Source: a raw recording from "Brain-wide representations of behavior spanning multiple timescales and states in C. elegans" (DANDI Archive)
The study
The authors image calcium across the head neurons of freely crawling adult C. elegans while measuring locomotion and feeding with a separate camera. They ask how neurons across the brain represent behaviour, over which timescales, and how this depends on the animal's state.

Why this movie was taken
It is one recording of a collection made to relate neural activity to behaviour; some animals, including this young adult (NeuroPAL strain SWF702), received one brief heat pulse. Here an infrared laser warms the worm by about 10 C for 1 s at about 16 s (near frame 27), gone within 3 s. Spots are neuronal nuclei, not identified here. Left: GCaMP (brighter with calcium) as recorded, turning with the head. Top right: the same, centred and rotated to hold the head roughly still. Bottom right: calcium-insensitive red nuclear markers, aligned alike; changes shared by both right panels are motion or focus. Spinning-disk volumes every 0.6 s, shown as maximum depth projections, so overlapping nuclei merge; fast movement smears them. The 100 frames (0 to 59.54 s) are an excerpt of a roughly 16 min recording. Pixels 0.36 µm; fixed contrast; bleaching uncorrected; view may be rotated or mirrored. Not chosen for what it shows; it may be uneventful.

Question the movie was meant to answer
Does GCaMP signal in head neurons change with the heat pulse or with the worm's movement, and in which nuclei?

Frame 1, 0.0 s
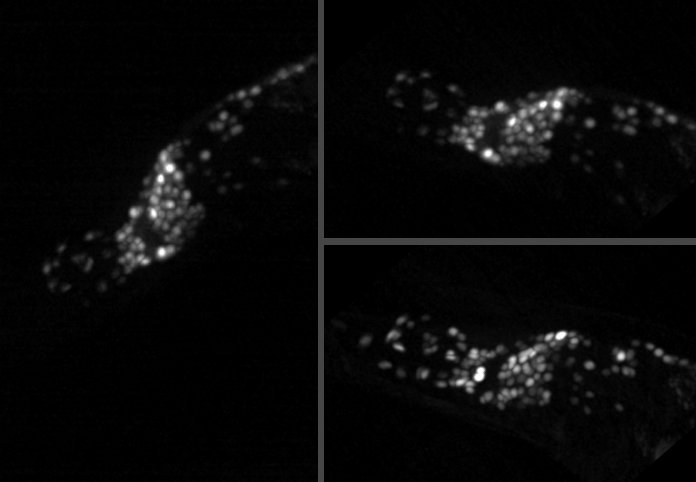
The worm's head holds most of its brain: ganglia packed around the pharynx, with sensory neurons, interneurons and motor neurons exchanging signals in the nerve ring. That neuropil contains few nuclei, so it probably accounts for the dark gap between the smaller anterior cluster and the denser ganglia behind it. The file of nuclei leading tailward is probably the start of the ventral nerve cord, which would make that edge ventral.

When these neurons depolarise, calcium enters through voltage-gated channels and reaches the nucleus, where GCaMP reports it with a lag of about a second or more. From other work, thermosensory neurons such as AFD sense warming, strong heat recruits nociceptive pathways, and command interneurons such as AVA drive reversal. The laser pulse will test how far such a signal spreads, and whether it outlasts the warmth.

Now, before the pulse, activity looks uneven. One nucleus on the probable dorsal edge beside the ring is bright in GCaMP but only modest in the red marker, suggesting high calcium rather than simply high expression. Two nuclei near the tailward end of the ventral row are as bright, and the hinder one has little red of its own; the strongest red there belongs to a neighbour. A nucleus at the front of the row behind the ring is also bright, but red is stronger there, so overlap may contribute. The head is bent relative to the body, consistent with crawling posture, but one frame cannot give direction.

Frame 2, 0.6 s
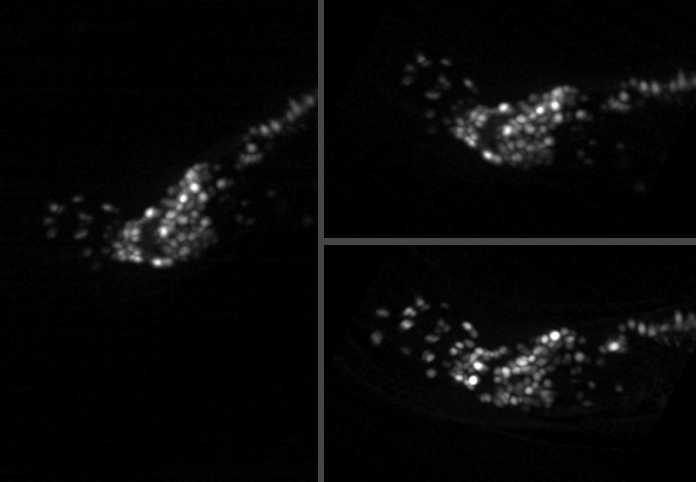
The worm is sweeping its head into a bend, probably ventral, as part of its crawling wave. In 0.6 s the nose and the anterior nerve cord have both swung toward the same side relative to the ganglia, so the file of cord nuclei now lies on the inside of the curve. Those nuclei and the small cluster ahead of them have crowded together, as expected if muscle on that side shortened. The red markers rearrange in the same way, so this is tissue bending rather than a calcium change.

From other work, head motor neurons such as SMD and RMD drive these bends, but none can be identified here. Most GCaMP levels hold steady, including the bright nucleus on the probable dorsal side. One nucleus on the ventral edge beside the nerve ring looks brighter in GCaMP without a clear red increase. It might be tied to the bend, but one volume cannot separate that from changed overlap or focus. This is a pre-heat baseline in which the animal is already moving.

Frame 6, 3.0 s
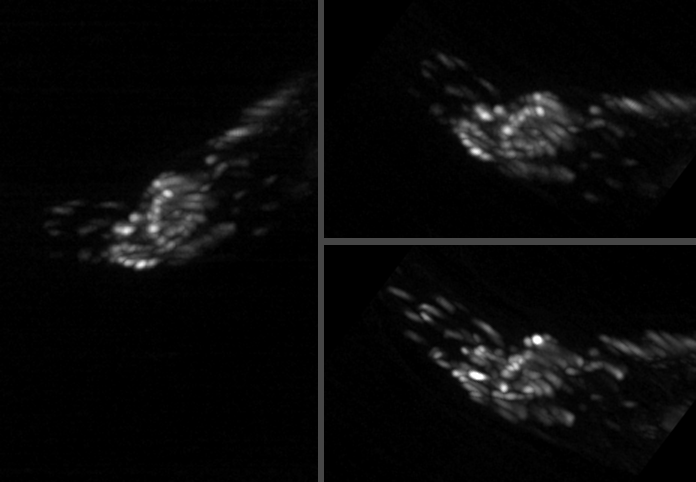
The worm first relaxes its bend, then starts to back up as it makes a deeper bend toward the same probable ventral side, well before the heat pulse. The head and nerve cord straighten by 1.2 s, pause nearly still at 1.8 s, then fold sharply by 3.0 s; tracking of the whole animal puts the start of a reversal at 2.4 s, within this fold. The ganglion on the inner side bunches into a rounded mass, while nuclei on the outer side spread into a strip reaching tailward. The red markers show the same shear, so muscle contraction is probably compressing one side and stretching the other. Motion streaks nuclei behind the ring, so their dimming says little about calcium.

One nucleus just ahead of the ring, toward the inner side, brightens in GCaMP by 1.8 s and stays bright through 3.0 s, without a clear matching red rise. Because it begins before the fold and the backing, it might belong to a neuron helping to drive either, though overlap remains possible. The ring-edge nucleus noted at 0.6 s no longer stands out as strongly, which weakens its link to bending. The bright dorsal nucleus persists.

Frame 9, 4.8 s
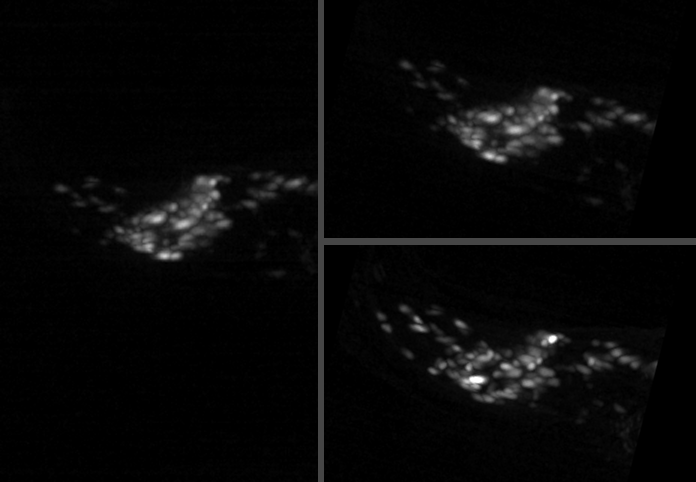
The worm is reversing, and its head neurons have begun to change activity with the change of direction. The fold stops at 3.6 s; by 4.2 s the far end of the nerve cord curves away from the probable ventral side, and by 4.8 s this turn has come closer to the ganglia while the nose stays bent ventrally. A bend moving headward along the body is what backing requires, and the tracked velocity is backward here, about 0.07 mm/s. The nuclei crowd into the dark ring gap in both channels, indicating tissue deformation.

The dorsal-edge neuron and the two bright nuclei of the posterior ventral row lose GCaMP, already clearly in the sharp volume at 3.6 s, while red at the first and at the hinder ventral one stays much as before. Calcium is therefore probably falling in cells that were active while the worm crawled forward.

The bright source ahead of the ring persists as the neck changes shape, which argues against a link to that movement alone. At 3.6 s it looks like two touching nuclei rather than one. The nucleus at the front of the row behind the ring also stays prominent, as it has since the start, but red is fairly strong there too.

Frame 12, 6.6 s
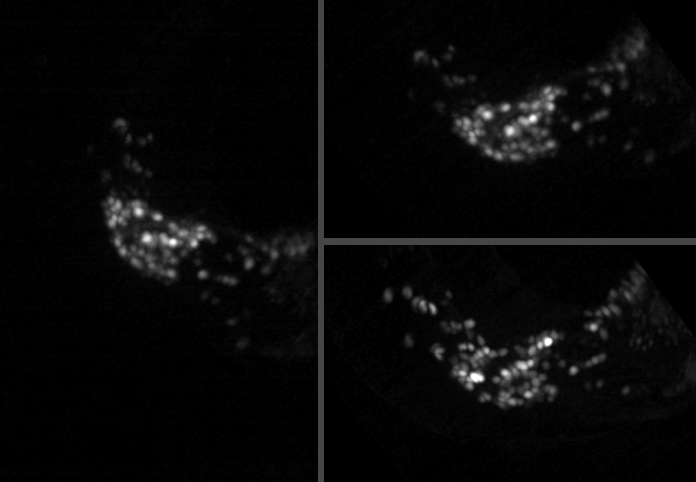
The worm keeps backing up while its neck reverses curvature within about a second, passing from an S-shape into a broad ventral C. At 5.4 s the cord still angles away from the ventral side. By 6.0 s the head has swung sharply ventral and the cord has nearly straightened, and by 6.6 s its far end curves ventrally too, while the nose bend eases little. Dorsal neck muscle is probably relaxing as ventral muscle contracts. Because the tracked velocity is backward, the neck curve is probably arriving from the body, with the worm swinging its head on top of that wave.

The bright nuclei just ahead of and just behind the ring stay bright in GCaMP through both neck postures, so their calcium does not simply follow bending. A second nucleus behind the ring stands out from 6.0 s and is the brightest by 6.6 s. This may be the first sign of a calcium rise some four seconds into the reversal, but red rises at the same place, so overlap with a neighbour may explain part of it. The dorsal-edge neuron continues its fall and is unremarkable by 6.6 s; its red has not fallen in step, so merged nuclei separating is a poor explanation. Forward-active cells thus go quiet as backing continues.

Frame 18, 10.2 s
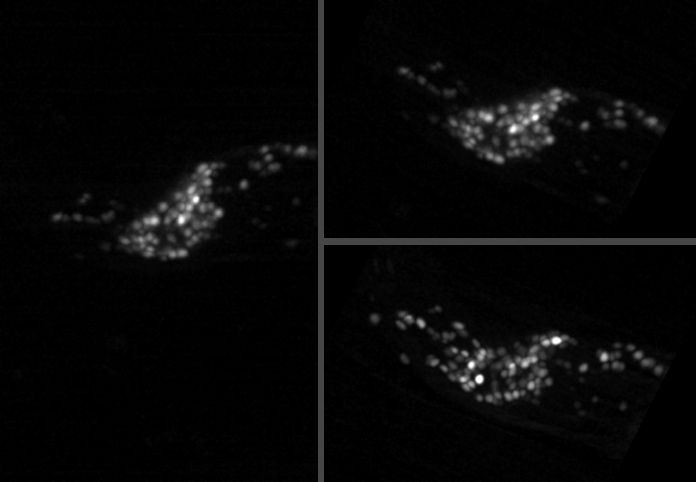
The worm is reversing, and a dorsal bend enters the neck from the body side while the head still holds its ventral curve. The broad ventral C lasts through 7.8 s. The far nerve cord then straightens by 8.4 s and turns dorsally by 9.6 s, and by 10.2 s this bend lies closer to the ganglia. Only then does the nose clearly unbend. This body-first order, like that at 4.8 s, is the headward wave of backward crawling, and the tracked velocity stays near 0.06 mm/s backward.

Two nuclei just behind the ring stay bright in GCaMP throughout, including the sharper volumes. At the second one red has returned to a modest level by 10.2 s while GCaMP stays high, which supports sustained high calcium rather than overlap. From other work, reversal-promoting neurons such as AVA hold calcium high through a reversal, so these nuclei are possible candidates, though unidentified.

The bright pair ahead of the ring dims gradually from about 9.0 s, before the head unbends, with red there unchanged, so its calcium is probably falling. None of this can be heat-evoked.

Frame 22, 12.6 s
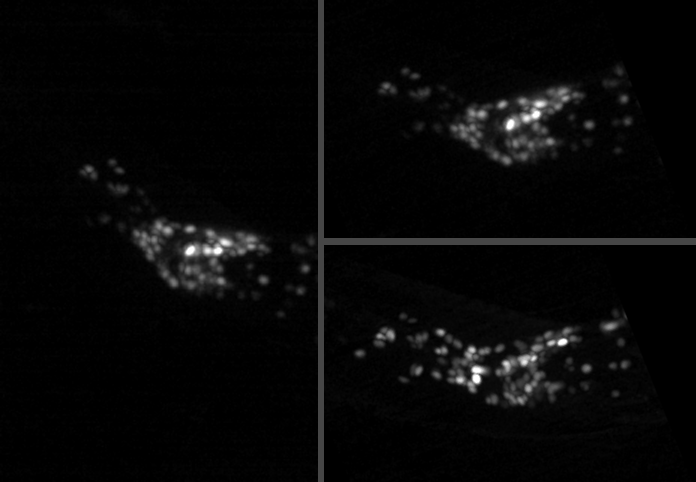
Two neurons just behind the ring raise their calcium further as the worm goes on reversing, strengthening the case for a real activity change before any heat. Their GCaMP grows brighter from 10.8 s and reaches the top of the display range, so its true height is hidden. By 12.0 to 12.6 s the more anterior one is among the brightest nuclei in the head, while red at the matching place does not rise. They keep their spacing through several postures, so changed overlap is a poor explanation. The pair ahead of the ring stays dimmer even in these sharper volumes, favouring a calcium fall there.

Meanwhile the dorsal bend reaches the region just behind the ganglia by 10.8 to 11.4 s, then the neck straightens by 12.6 s. The nose drifts only modestly toward the ventral side over the same time. The tracked velocity remains backward, so this small nose movement is a head swing within the reversal rather than a change of direction. The sustained rise over some ten seconds of backing fits neurons encoding a reversal command, as AVA, AIB or RIM do in other work, but their identity remains a guess.

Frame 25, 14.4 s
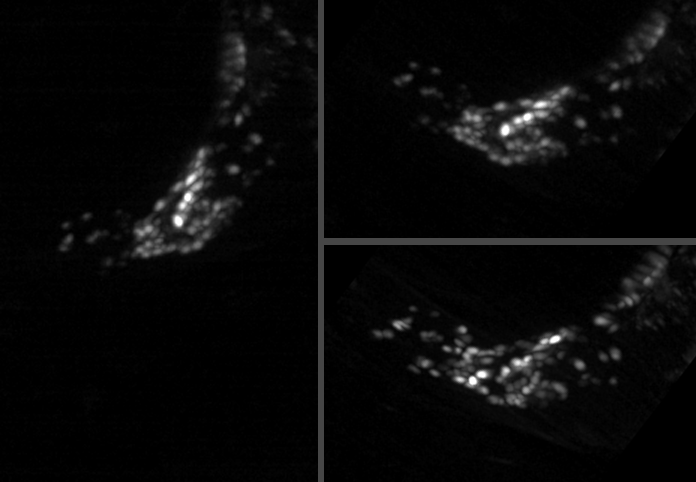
The worm, still reversing, takes a ventral bend into its neck from the body side. The nose holds a modest, nearly constant ventral angle from 12.6 to 13.8 s while the neck folds by some 40 degrees. By 14.4 s a long stretch of nerve cord curls into view on the concave side, with the nose only starting to follow. This body-first order fits the backward velocity tracked here, about 0.06 mm/s. Cord nuclei are packed into a stack of transversely stretched shapes in both channels, as shortening ventral muscle would produce, although motion may add to it. This dense file supports my ventral assignment.

The two neurons behind the ring keep calcium high throughout this fold, so their signal does not track neck curvature. A nucleus between them and another nearer the ventral edge stand out by 13.2 to 13.8 s, but the one between them is also strong in red, so only the ventral-edge one is a good candidate for a calcium rise, and crowding could contribute there. These neurons therefore enter the heat pulse, due in about 1.6 s, already active and with GCaMP at the top of the display range, which leaves little room to detect a further rise.

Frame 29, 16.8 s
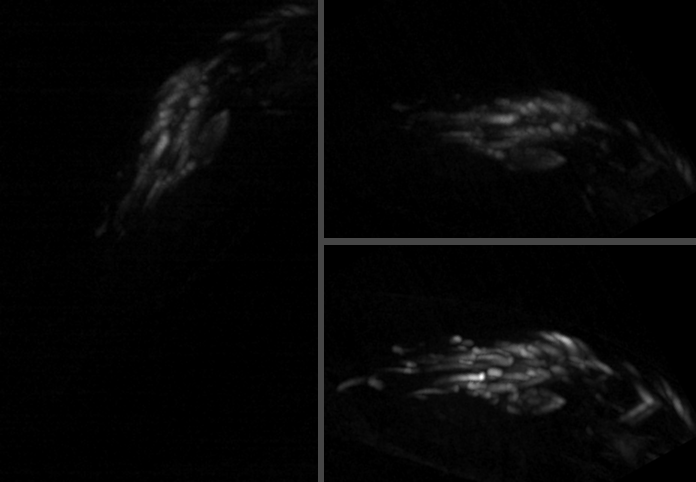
The worm jerks violently backward just after the heat, within a reversal that had already lasted about 14 s. At 16.2 s, around pulse onset, its nuclei are still sharp and its nose still bent ventrally. By 16.8 s the head has straightened, the ganglia have jumped about 24 µm tailward faster than the stage followed, and nuclei are drawn into streaks along the head axis in both channels. From 15.0 to 16.2 s the neck was straightening and the far cord turning dorsally, the ordinary wave of backing. Heat therefore did not start this reversal but probably added a nociceptive jerk. In other work heat above about 35 °C triggers avoidance through AFD and FLP [PMC3308950]; whether a 10 °C step reaches that here is unknown.

The row of nuclei behind the ring stayed bright until 16.2 s. GCaMP then falls by nearly half across the whole head while red falls only about 11 percent. Equally shared blur or defocus cannot explain that difference, and silencing every neuron at once is unlikely with a slow nuclear report, so the warmed sensor probably fluoresces less. Heat-evoked calcium cannot yet be judged.

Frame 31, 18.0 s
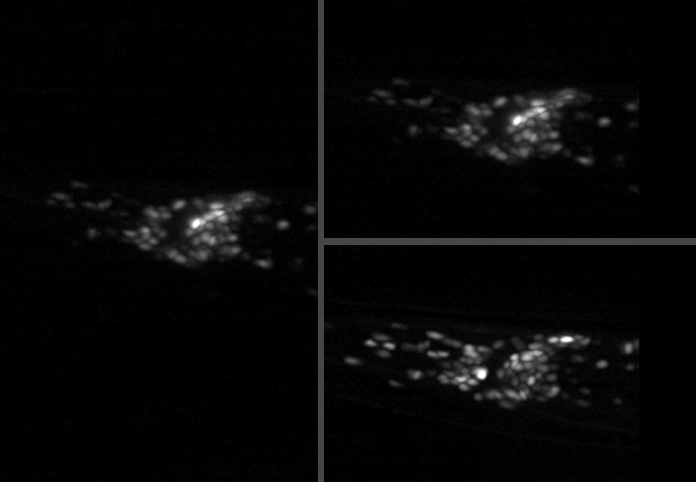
The worm comes out of the jerk with its head straightened but is still reversing, while neurons just behind the nerve ring keep their calcium high. By 17.4 s the nuclei are sharp again and head and neck lie nearly in line, a posture that lasts to 18.0 s apart from a slight bend toward the nose. The ganglia shorten along the body axis and the ring gap widens in both channels, so this is tissue deformation.

GCaMP recovers most of its brightness within 0.6 s, although across the head it remains about 10 percent low relative to red even in these sharp volumes. Blur cannot cause that, so the sensor is probably still warm, which fits warmth that takes up to 3 s to leave. A recovery shared by all nuclei also argues against silencing.

The front nucleus of the row behind the ring is now the brightest in the head, at the top of the display range, with only modest red at its place. It was among the neurons already active before the pulse, so its signal could be continued reversal drive, heat-evoked activity or both. No brain-wide surge is evident, and no nucleus that was dim before the pulse stands out.

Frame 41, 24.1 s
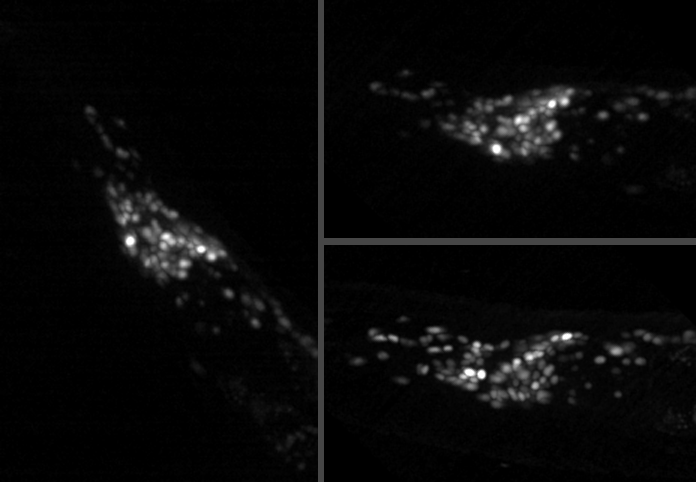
The worm stops reversing and crawls forward, and its head neurons switch activity pattern with that change. Tracking puts the end of the reversal at 19.8 s, followed by forward crawling at about 0.10 mm/s from 21 s. Of the two reversal-active neurons behind the ring, the partner fades steadily from about 19.8 s. The front one dims only a little by 24.1 s, when red there has risen, so an overlapping nucleus may hide more of its fall. Over the same period, one neuron on the dorsal edge beside the ring starts to brighten at 21.0 s, is strong by 22.3 s and is the brightest by 24.1 s, with steady red, so a calcium rise is likely. The posterior ventral row follows, its forward member from 22.3 s and its hinder one from about 23.5 s.

The head and neck hold a shallow ventral curve through 21 s, and the nose swings further ventrally by 22.3 to 22.9 s before easing, so the restart includes only a shallow turn.

The dorsal neuron is probably the one that was bright during forward crawling at the start. RID, a single dorsal neuron more active in forward movement [PMC5120884], is one candidate. A delayed heat response remains possible, but the change of direction is the nearer event.

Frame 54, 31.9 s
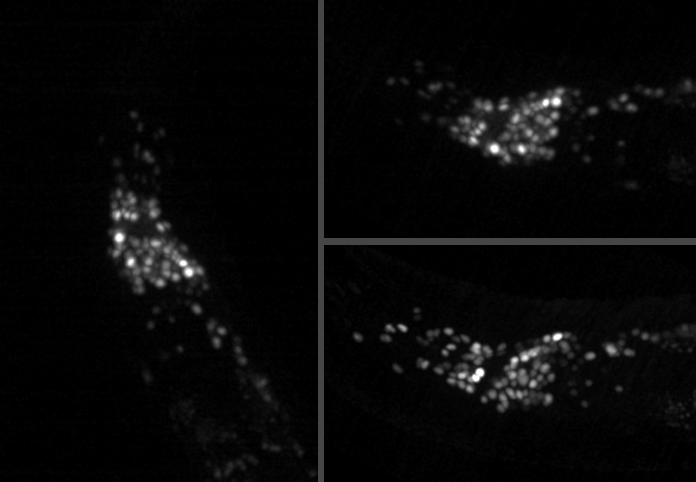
The worm slows to a pause, yet the set of neurons that switched on with forward crawling stays active long after the warmth has gone. After a brief readjustment near 26.5 s, when the ganglia stretch in both channels, the head and neck hold a shallow ventral curve and the nuclei stay sharp. Tracked velocity falls from about 0.04 mm/s to nearly zero, so this is a pause rather than slow crawling.

The dorsal-edge neuron that rose after the reversal stays bright to 31.9 s. A second neuron, just behind it on the dorsal side, stands out from about 26 s and stays bright with steady red, so its calcium probably rose. Two neighbours in the posterior ventral row also persist, and the hinder one becomes slightly the brighter; it has little red of its own, the strong red nearby belonging to another nucleus, so high calcium is likely. The partner in the row behind the ring fades to its lowest level, while the front site keeps moderate GCaMP over strong red, consistent with the reversal-linked activity having ended.

These signals outlast both the posture change and the forward run, so neither bending nor speed alone explains them. They could reflect a readiness to move forward, or a lasting heat-induced state.

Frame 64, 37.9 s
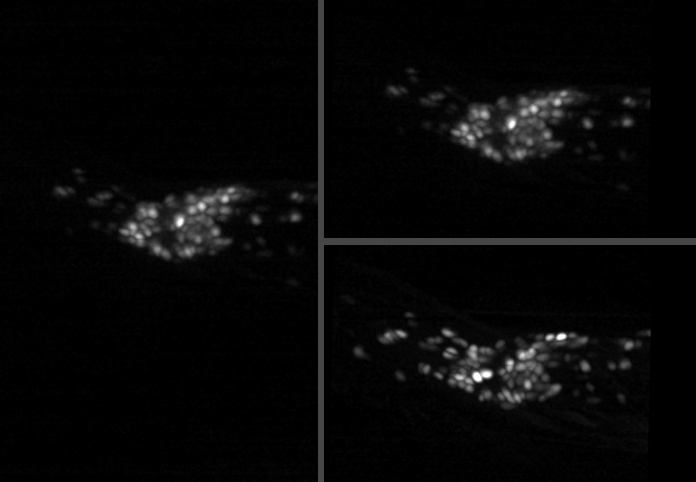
The worm starts a second reversal with no new heat, and its brain swaps back to the earlier reversal pattern. Tracking puts the onset at 33.1 s. One nucleus at the front of the row behind the nerve ring stands out by 33.7 s, strengthens through 36.1 s and is the brightest in the head at 37.9 s, with only modest red at its place. By position, it is probably the neuron active before and just after the pulse. Its partner farther along the row begins to return from about 37 s.

The forward member of the posterior ventral pair drops first, at 33.1 s, the two dorsal neurons fade to ordinary brightness by about 34.9 s, and the hinder member of the pair lingers to about 36 s. The two groups thus briefly overlap before exchanging, although slow nuclear GCaMP would blur a sharp switch.

This second exchange supports opposing circuit states for reversal and forward drive, which some models of this circuit treat as mutually inhibiting [PMC12768384]. It weakens my suggestion of a lasting heat-induced state, at least in these neurons. Head and neck meanwhile swing dorsally almost as one unit, fastest after 36.1 s, so the main bend is probably farther back, out of view.

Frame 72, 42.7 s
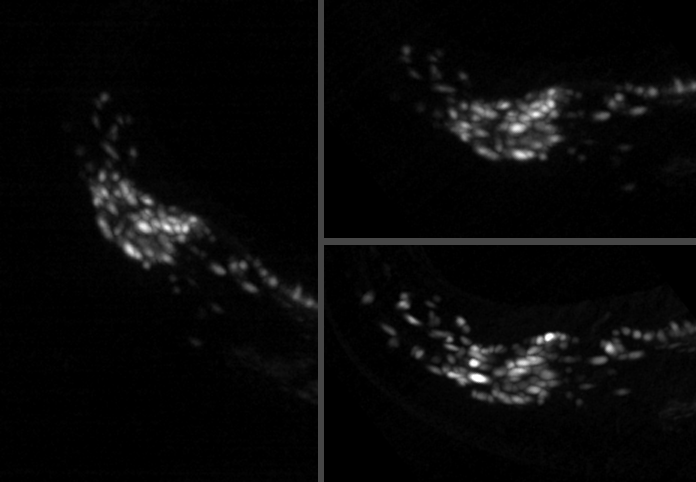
The worm ends its second reversal and swings its head ventrally, repeating the switch seen after the heat without another pulse. Tracking puts the end of backing at 40.3 s. The front neuron of the row behind the ring keeps high calcium through about 41.5 s, joined from 38.5 s by its partner farther back, while head and neck stay nearly straight. A neuron on the dorsal edge then rises from 40.3 s and by 42.1 s nearly matches them. It sits behind the one that rose at 21 to 24 s: its distance from the red landmarks and its stronger, steady red mark it as the second dorsal neuron, which came on near 26 s. The first dorsal neuron is still dim, so the order of recruitment differs between the two switches.

The rise begins as backing stops and before the fast ventral swing of the head between 40.9 and 42.7 s, so bending alone is a poor explanation. This repetition makes a delayed heat response less likely and a recurring reversal-to-forward transition more likely. At 42.7 s, nuclei stretch along the head axis in both channels, so calcium comparisons there are unreliable.

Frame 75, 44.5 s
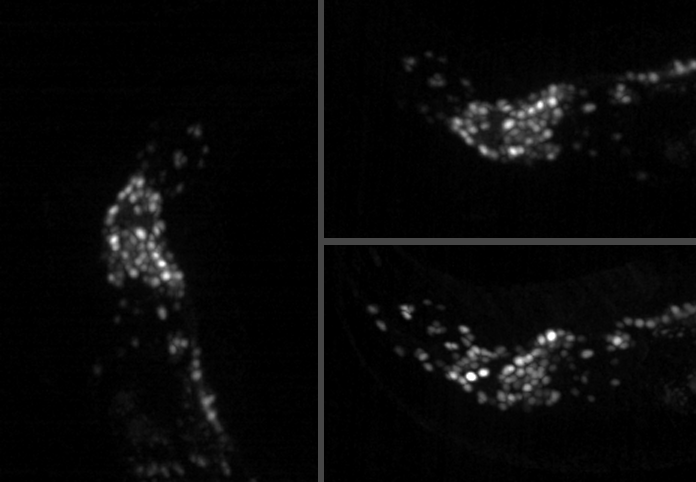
The worm continues its ventral turn as it crawls forward at about 0.07 mm/s, and the activity set that followed the post-heat switch is returning. Head and neck rotate ventrally together, quickly until 43.9 s and then slowly, while their own curvature changes only modestly, so much of the bend probably lies farther back. Other nuclei come into view crosswise behind the neck, perhaps a sharply curved stretch of body; too little is visible to call this an omega turn.

With nuclei round again and the ring gap reopened, calcium can be compared once more. Two neighbours in the posterior ventral row stand out in GCaMP from 43.3 s and are among the brightest by 44.5 s; position suggests they are the pair active around 23 to 35 s. Neither has strong red of its own. The second dorsal neuron stays bright, and the first, beside the ring, is only beginning to rise. The partner in the row behind the ring fades. The front site still looks fairly bright, but red there has roughly doubled as nuclei shift over one another, so lingering calcium cannot be separated from overlap.

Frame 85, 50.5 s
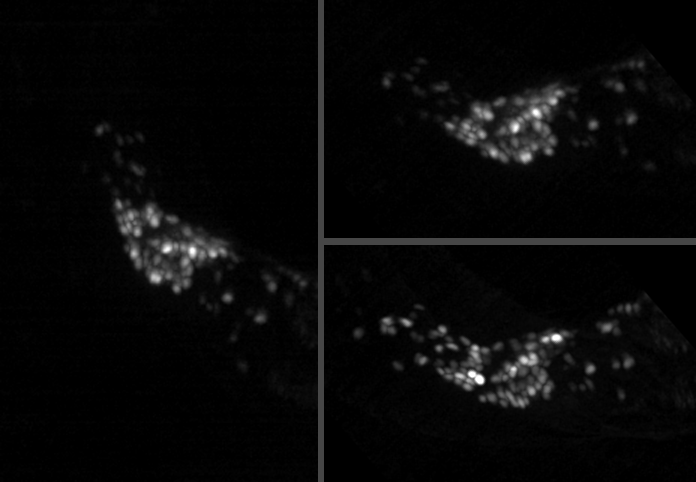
The worm pauses for about three seconds, then starts a third reversal at 48.7 s, and the balance of activity behind the nerve ring shifts again without a new pulse. From 45.7 to 47.5 s posture barely changes and tracked velocity is near zero. The posterior ventral pair and both dorsal neurons keep bright GCaMP, the first dorsal one peaking near 46.9 s. This plateau shows that their signal does not need ongoing movement.

As backing starts, all four begin to dim in the same volume, at 48.7 s. The head swing is visible from 49.3 s and is large by 50.5 s. Head and neck turn mostly together and stay ventrally concave, so body curvature farther back probably changes most. By then the hinder neuron of the pair is no longer prominent although its weak red is unchanged, indicating a calcium fall. The front neuron and its partner now stand out; the partner had begun to rise around 48 to 49 s, though tissue shear leaves its identity uncertain.

The combination matches the earlier reversals. The second dorsal neuron has not fully faded, which again suggests gradual overlap between states.

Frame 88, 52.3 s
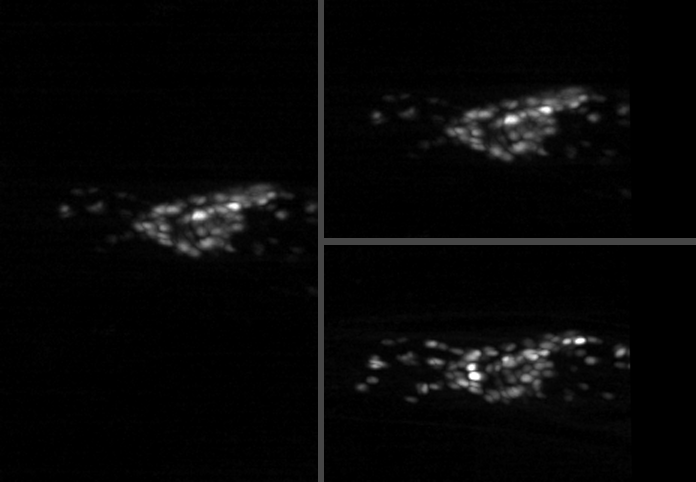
The worm, now reversing, straightens its head and neck while its brain settles into the pattern of the earlier reversals. The neck loses most of its ventral curve by 51.7 s, and the nose comes nearly into line by 52.3 s. At 51.1 s neck nuclei are already drawn out along the body axis while the ganglia stay sharp, so the movement may begin farther back, as it should when the tracked velocity is backward.

The front neuron of the row behind the ring and its partner farther along remain the brightest. They can be followed as one pair through the swing, which resolves the second's uncertain continuity, though not its identity. The hinder posterior neuron fades further in GCaMP while its weak red does not fall in step, supporting a calcium fall. Both dorsal neurons lose prominence by 51.7 to 52.3 s, so the overlap between states is ending. By 52.3 s axial stretching and blur affect both channels, so finer calcium changes cannot be judged.

